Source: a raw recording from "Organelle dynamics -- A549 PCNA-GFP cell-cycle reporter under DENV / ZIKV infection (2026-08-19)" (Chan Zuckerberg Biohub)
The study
A549 human lung adenocarcinoma cells, endogenously tagged with PCNA-GFP, were left uninfected (well B2) or infected with dengue (B3) or Zika virus (B4) at MOI 5, with 70,000 cells seeded per well. They were imaged in 3D on the mantis label-free and light-sheet microscope. The collection follows a cell-cycle reporter under infection, with 25 fields per condition and one well each.

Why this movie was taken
It is one dengue field of many, not chosen for what it shows, and may be uneventful. Left: PCNA-GFP fluorescence (white), a reporter of S-phase DNA replication foci. Right: label-free phase of the same field, one plane. No channel reports which cells are infected. There are 67 frames, 30 min apart, from 5 h to 38 h after infection, so the addition of virus is not filmed; 0.227 µm per pixel. The fluorescence is a projection that may miss part of the cells' depth, shown at gamma 0.55 with fixed contrast; the brightest parts can saturate. Bleaching, drift and focus are uncorrected. Fields of one well can overlap and are not independent replicates.

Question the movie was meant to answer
In a dengue-exposed culture, how do PCNA pattern and brightness, cell division, and cell shape and number behave over time, and does anything differ from the uninfected and Zika wells?

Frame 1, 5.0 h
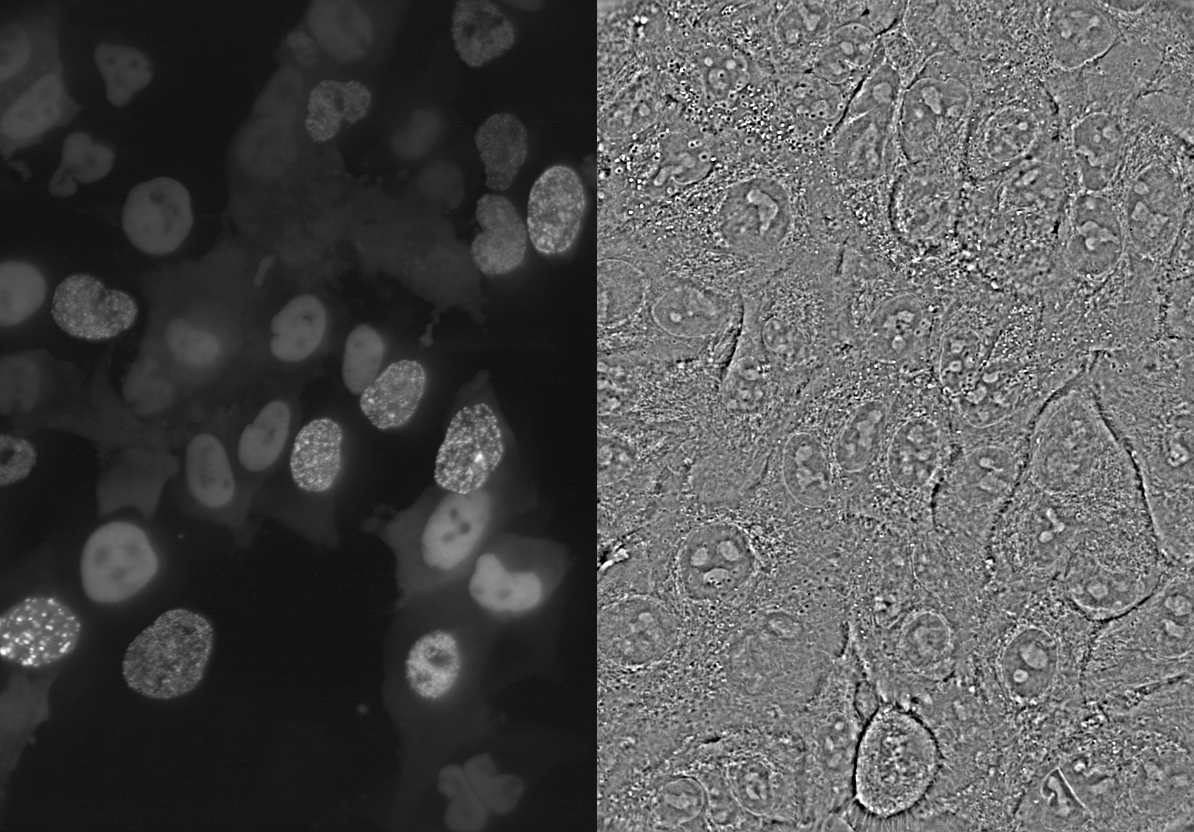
These A549 lung carcinoma cells form a nearly continuous sheet, and each carries GFP on its own PCNA, the sliding clamp that holds DNA polymerase on the template. PCNA spreads through the nucleoplasm in G1 and G2 and gathers at replication sites in S phase, from many fine foci early to fewer, larger ones late, when heterochromatin is copied. Dengue, a positive-strand RNA virus, replicates on ER membranes in the cytoplasm, so any effect on PCNA would be indirect, through cell-cycle control, stress or death. The experiment asks whether cycling, division and survival change.

At 5 h the population is asynchronous and still replicating DNA. Several nuclei hold dense fine foci, while one at the field's edge has large, bright, separate foci, suggesting late S. Others are smooth with dark nucleoli, so G1 or G2, which one frame cannot separate. PCNA level varies widely, and some nuclei plain in phase, such as one near the empty-looking lower centre, show almost no signal, so the reporter misses part of the population. One such cell is rounded, perhaps entering mitosis or detaching. Most cells are flat with clear nucleoli; nothing yet identifies infection, and viral replication is probably only beginning.

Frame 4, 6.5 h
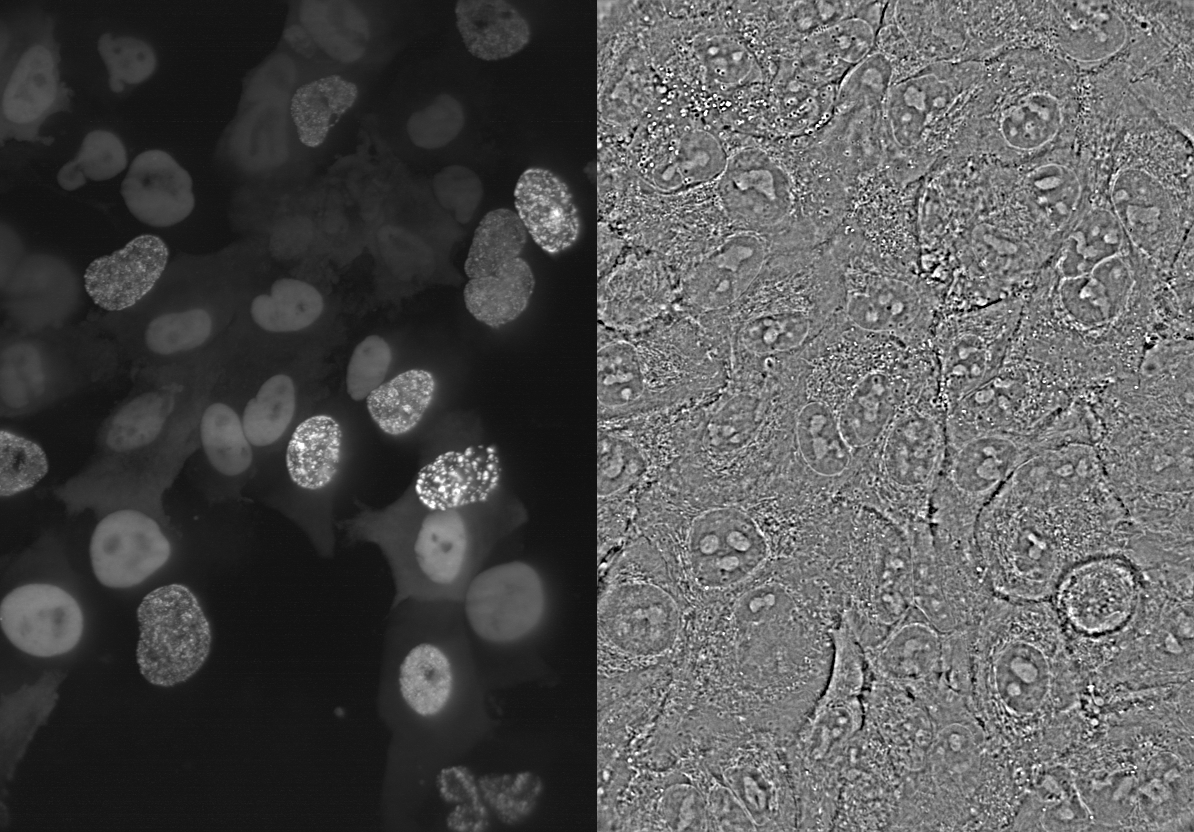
The cycle is running through S, G2 and mitosis with no visible block. The edge cell with large, separate PCNA foci lost them within the first half hour and stayed smooth and bright, so its clamps left chromatin as replication finished and it is now in G2, which supports the late-S reading. Another nucleus is approaching that point: its foci grew larger, brighter and more separate, probably as mid-S gives way to late heterochromatin replication. Foci also strengthened in its two S-phase neighbours. The lobed nucleus at the lower edge gained foci, possibly S entry, though focus could contribute.

The rounded, reporter-dim cell was mitotic: it pinched into two blebbing halves by 5.5 h, then flattened. By 6.5 h a smooth, indented nucleus had given way to a rounded cell with PCNA spread evenly and more dimly through it, as expected after nuclear envelope breakdown, so it had been in G2. A cell at the opposite edge probably divided too. Dengue's effect, if any, is not yet evident here.

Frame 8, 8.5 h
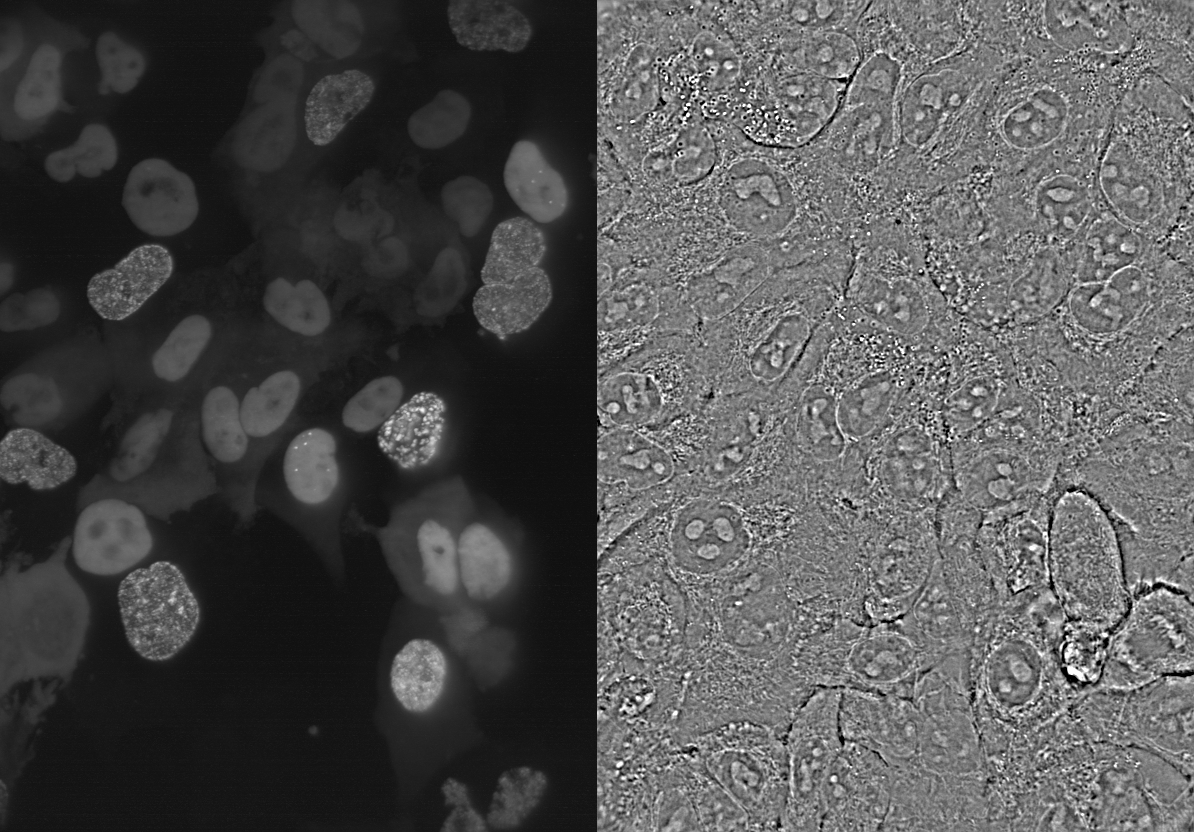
Three cells finished copying their DNA in this interval, and the order was the same in each. PCNA foci became large and separate, then fewer while the nucleoplasm between them brightened, and within about an hour the nucleus was smooth. The clamps are being unloaded as the last late-replicating regions finish, returning PCNA to the soluble pool. The central nucleus still holds a few pinpoints, probably the final replication sites. Its neighbour's foci have coarsened, so it is probably next. The bright nucleus below it has been finely textured around PCNA-poor nucleoli since 5.0 h, so it is progressing through S rather than just entering.

The mitotic cell reached metaphase at 7.0 h, with a PCNA-poor bar where the chromosome plate excludes the protein, and had split by 7.5 h; its daughters are now dim. The cell at the opposite edge that shed its coarse foci by 5.5 h had rounded around a PCNA-poor plate by 7.5 h, so its G2 lasted only about two hours. By 8.0 h it had flattened with PCNA still spread through the cytoplasm; any second daughter lies beyond the field. S-phase completion and mitosis continue, with no dengue-linked block apparent.

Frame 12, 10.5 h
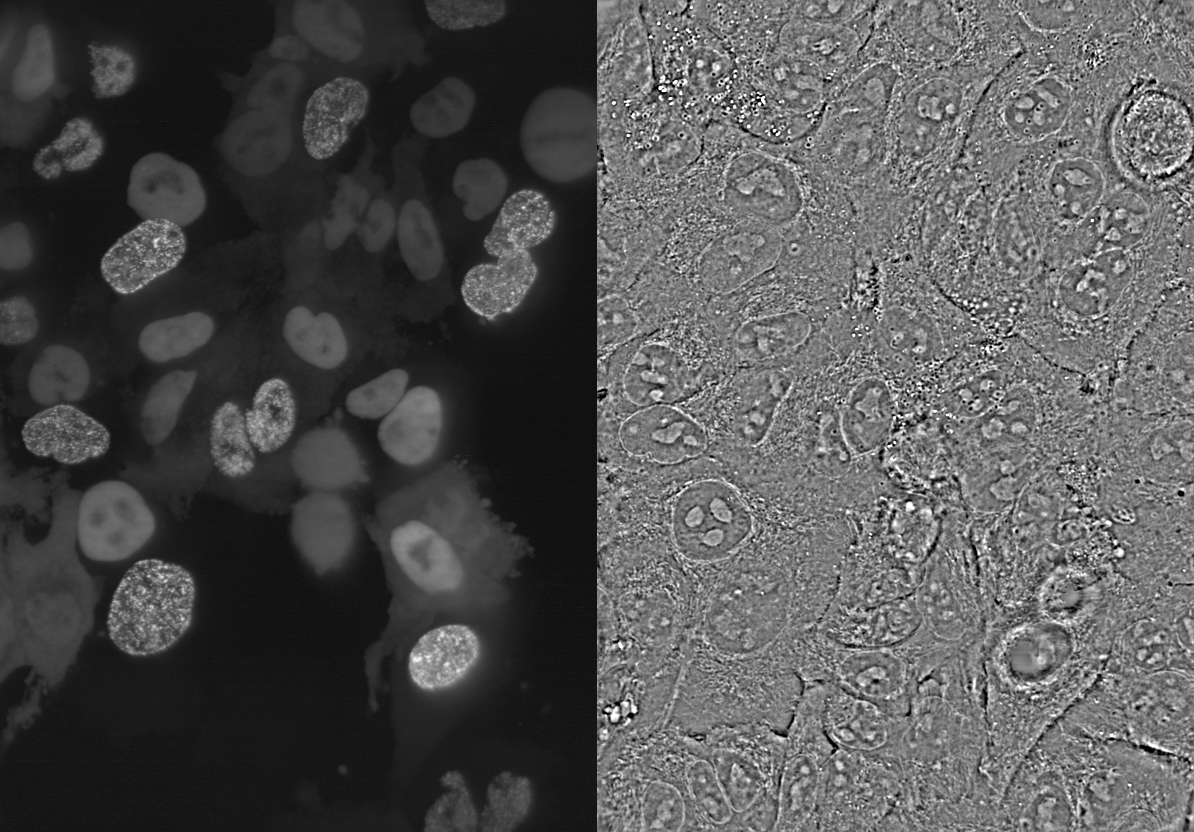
Cells are now passing the three main cycle transitions within two hours. The central nucleus lost its last PCNA pinpoints by 9.5 h, was in metaphase at 10.0 h with PCNA spread through the rounded cell except at the chromosome plate, and had split by 10.5 h. The similarly speckled edge cell, which shed most clamps by 8.5 h, reached metaphase at 10.5 h. Of the bright paired nuclei near the gap, the one that finished S by 7.5 h was in mitosis at 9.0 h. From the main loss of clamps to mitosis, G2 therefore took only about one and a half to two hours in all three. The pinpoints that outlast that loss could be final replication sites or residual, repair-associated clamps.

The coarse-foci neighbour of the central cell cleared by 10.0 h, as predicted. Two adjacent smooth nuclei gained foci together from 9.0 h, and two lobed nuclei did so by 9.5 h; these were in G1 and began replicating. Such matched timing suggests sisters. S entry, completion and division all continue, with no sign of a dengue-linked arrest.

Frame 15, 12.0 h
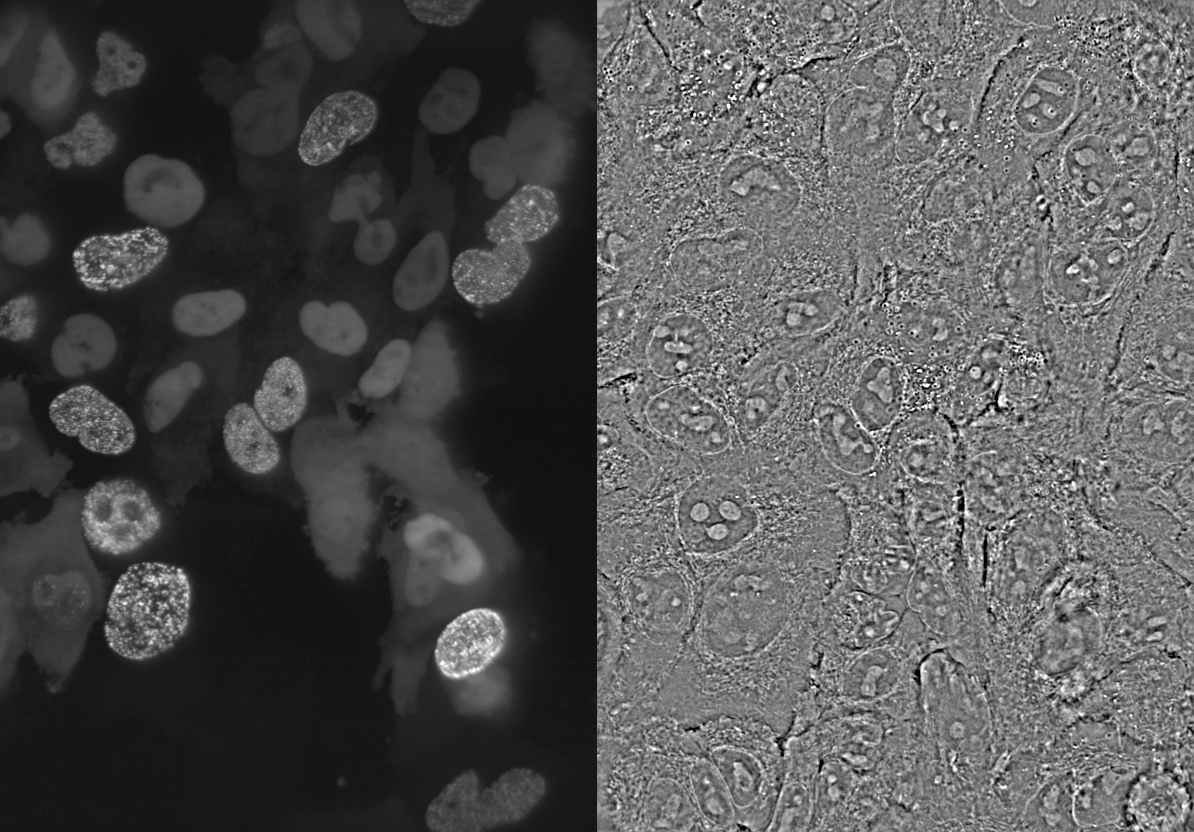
The cells keep cycling, and one round nucleus near the gap shows how quickly replication can start. Its PCNA was smooth at 10.5 h, had faint foci at 11.0 h, and by 11.5 h formed dense foci around PCNA-poor nucleoli, so it was in G1 and loaded clamps at many origins within about an hour. The larger nucleus beside it is further along, its foci growing brighter and more separate.

The central cell's former neighbour, which cleared its coarse foci by 10.0 h, divides here: PCNA spread through the cell at 11.0 h as its envelope broke down, and two daughters with PCNA-poor centres, probably still-compact chromatin, lay there by 11.5 h. Its G2 was again about one and a half hours. By contrast, the remaining bright nucleus of the pair near the gap stays intact, lobed and smooth, with neither foci nor mitosis since 5.0 h, so it is resting in G1 or G2. The edge metaphase cell had also split by 11.0 h. These daughters and the earlier central pair are flattening, with PCNA still dim and diffuse, probably because nuclear import is incomplete. A reporter-dark cell has rounded at the lower edge, perhaps for mitosis. Nothing yet points to a general dengue-linked arrest.

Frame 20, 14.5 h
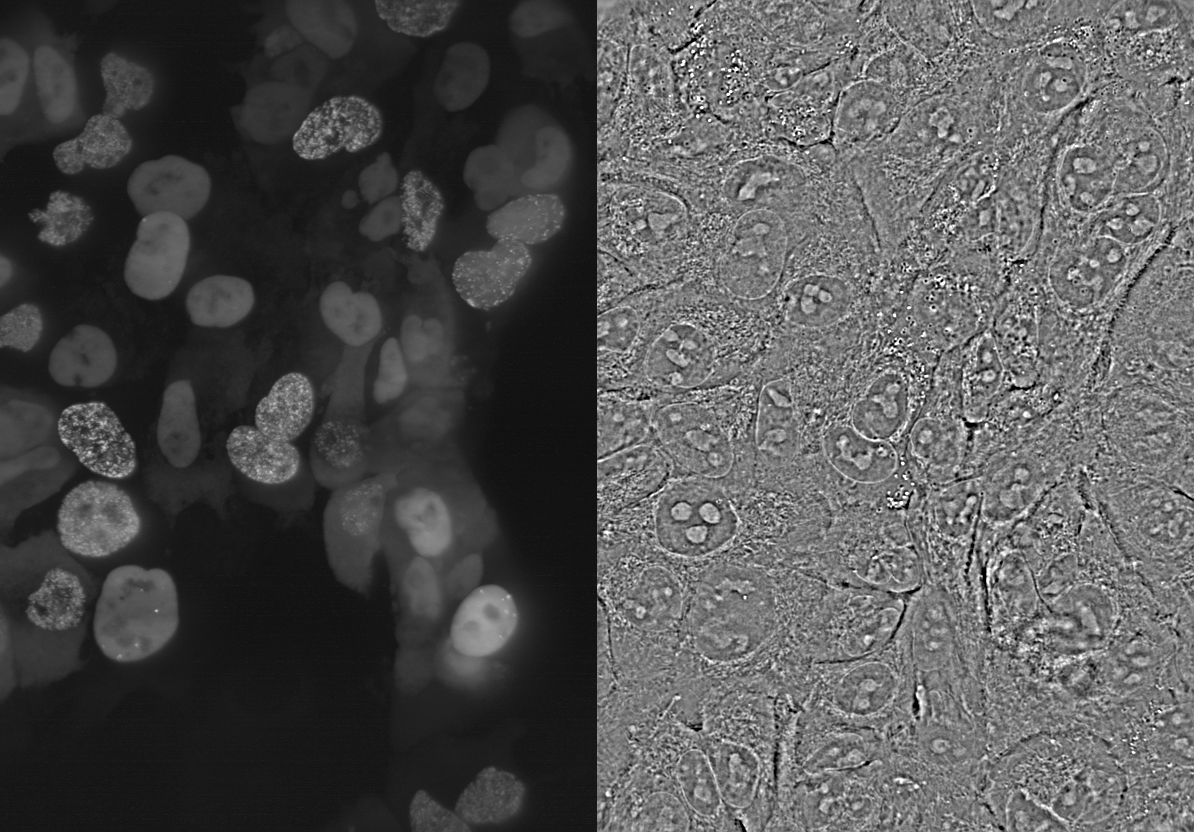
Three nuclei finish S phase while several others begin it, so the population is still cycling through replication. In the large nucleus beside the gap, PCNA gathered into big bright foci by 13.0 h, then most clamps dispersed within 30 min, leaving a smooth nucleoplasm with pinpoints; an upper nucleus did the same. The bright nucleus across the gap followed between 13.5 and 14.5 h. The drop is abrupt, probably because many late-replicating domains finish together, and the few lingering clamps could be final forks or repair sites.

An oval nucleus loaded foci from 13.0 h, as did a lobed one near the opposite edge. Two recently divided cells above the gap gained foci together by 14.5 h, and the edge cell with cytoplasmic PCNA had them from 12.5 h. Replication can thus start while much PCNA remains cytoplasmic. G1 may have lasted only about four hours, plausibly helped by A549's known p16 loss. No dengue-linked S-phase block is apparent.

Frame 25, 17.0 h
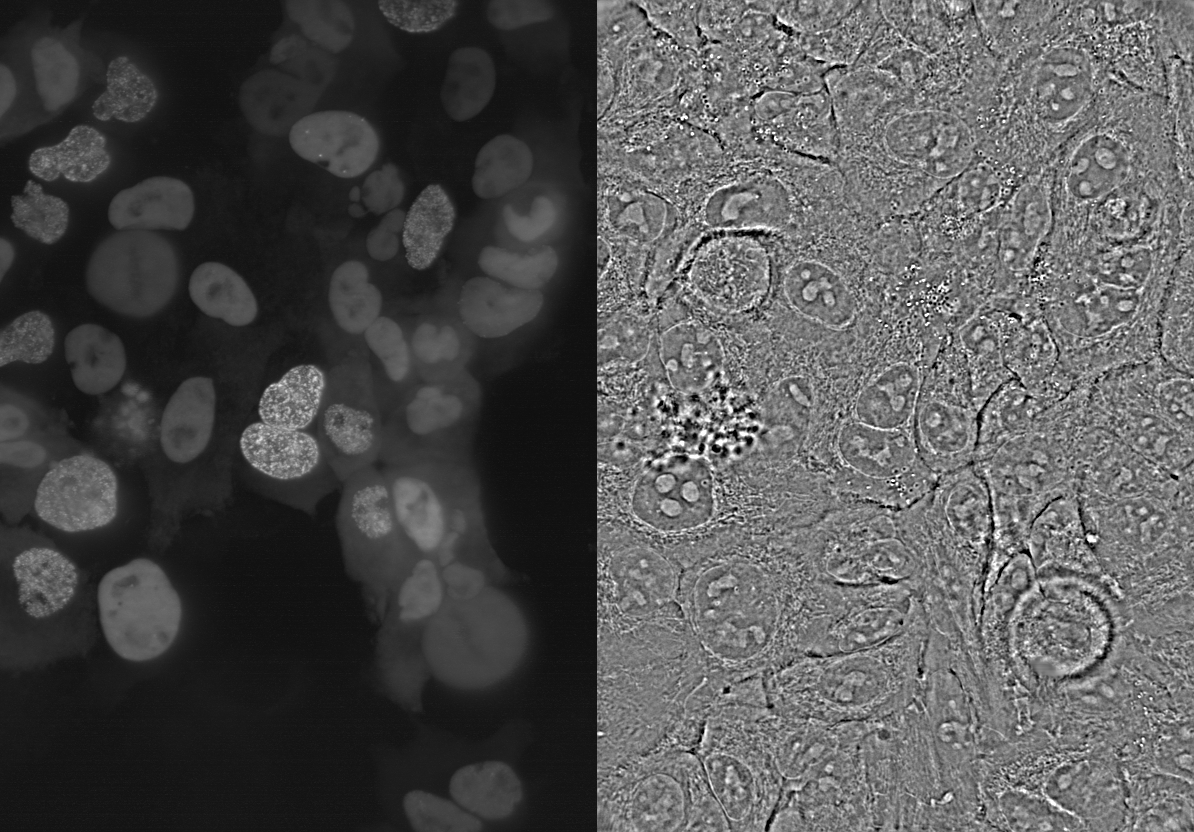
An S-phase cell dies here, the first clear death in this field. The oval nucleus at the left of the sheet still had bright, separate PCNA foci at 15.0 h. It then dimmed, and by 16.0 h was shrunken and misshapen. By 16.5 h its PCNA was a compact, smooth mass in a blebbing cell, which had broken into scattered lumps by 17.0 h. That sequence suggests apoptosis. Dengue can cause it, but replication stress or ordinary culture loss could too, and one death cannot decide.

The other cells keep cycling. The bright nucleus across the gap finished replication around 14 h and was at metaphase by 17.0 h, with a PCNA-poor plate, so its G2 lasted about three hours or less. The nucleus in the upper left part of the sheet that shed its foci by 13.5 h reached metaphase at the same time, after about three and a half hours. Both took longer than the one and a half to two hours seen before 11 h, though two cells cannot show a trend. An upper nucleus gathered coarse foci by 16.0 h and lost nearly all of them by 16.5 h, while the two new daughters above the gap strengthened theirs. There is still no general arrest.

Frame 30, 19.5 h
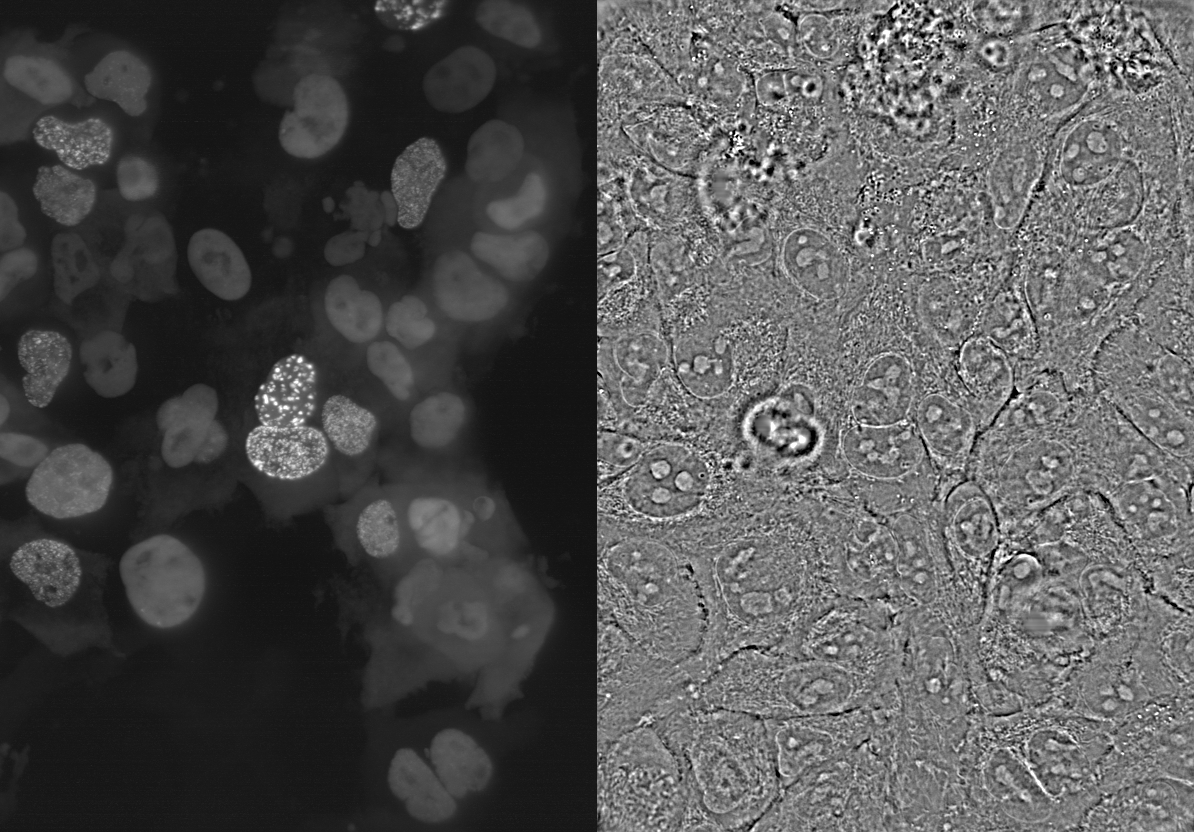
More cells are dying here, and not only in S phase. The smooth nucleus above the upper metaphase cell, in G1 or G2, shrank by 18.0 h and was a compact, bright ball by 19.0 h in a blebbing cell, a sequence resembling apoptosis. By 19.5 h two more cells at the top edge look blebbed and granular, but their nuclear state is unclear. The earlier corpse has drawn together into one compact body against a neighbour's nucleus. Clustered deaths around 18–19 h could reflect advancing dengue infection, but only the uninfected well can test that against culture stress or imaging.

Survivors still cycle. Both metaphase cells split by 17.5 h, and their daughters flattened with PCNA still dim and partly cytoplasmic. In the central touching nuclei, the upper one reached large, separate foci by 19.0 h, probably late S, while the lower one lags. A large smooth nucleus by the gap, apparently the one that finished replication near 13.5 h, has not divided, so its G2 is longer than others'.

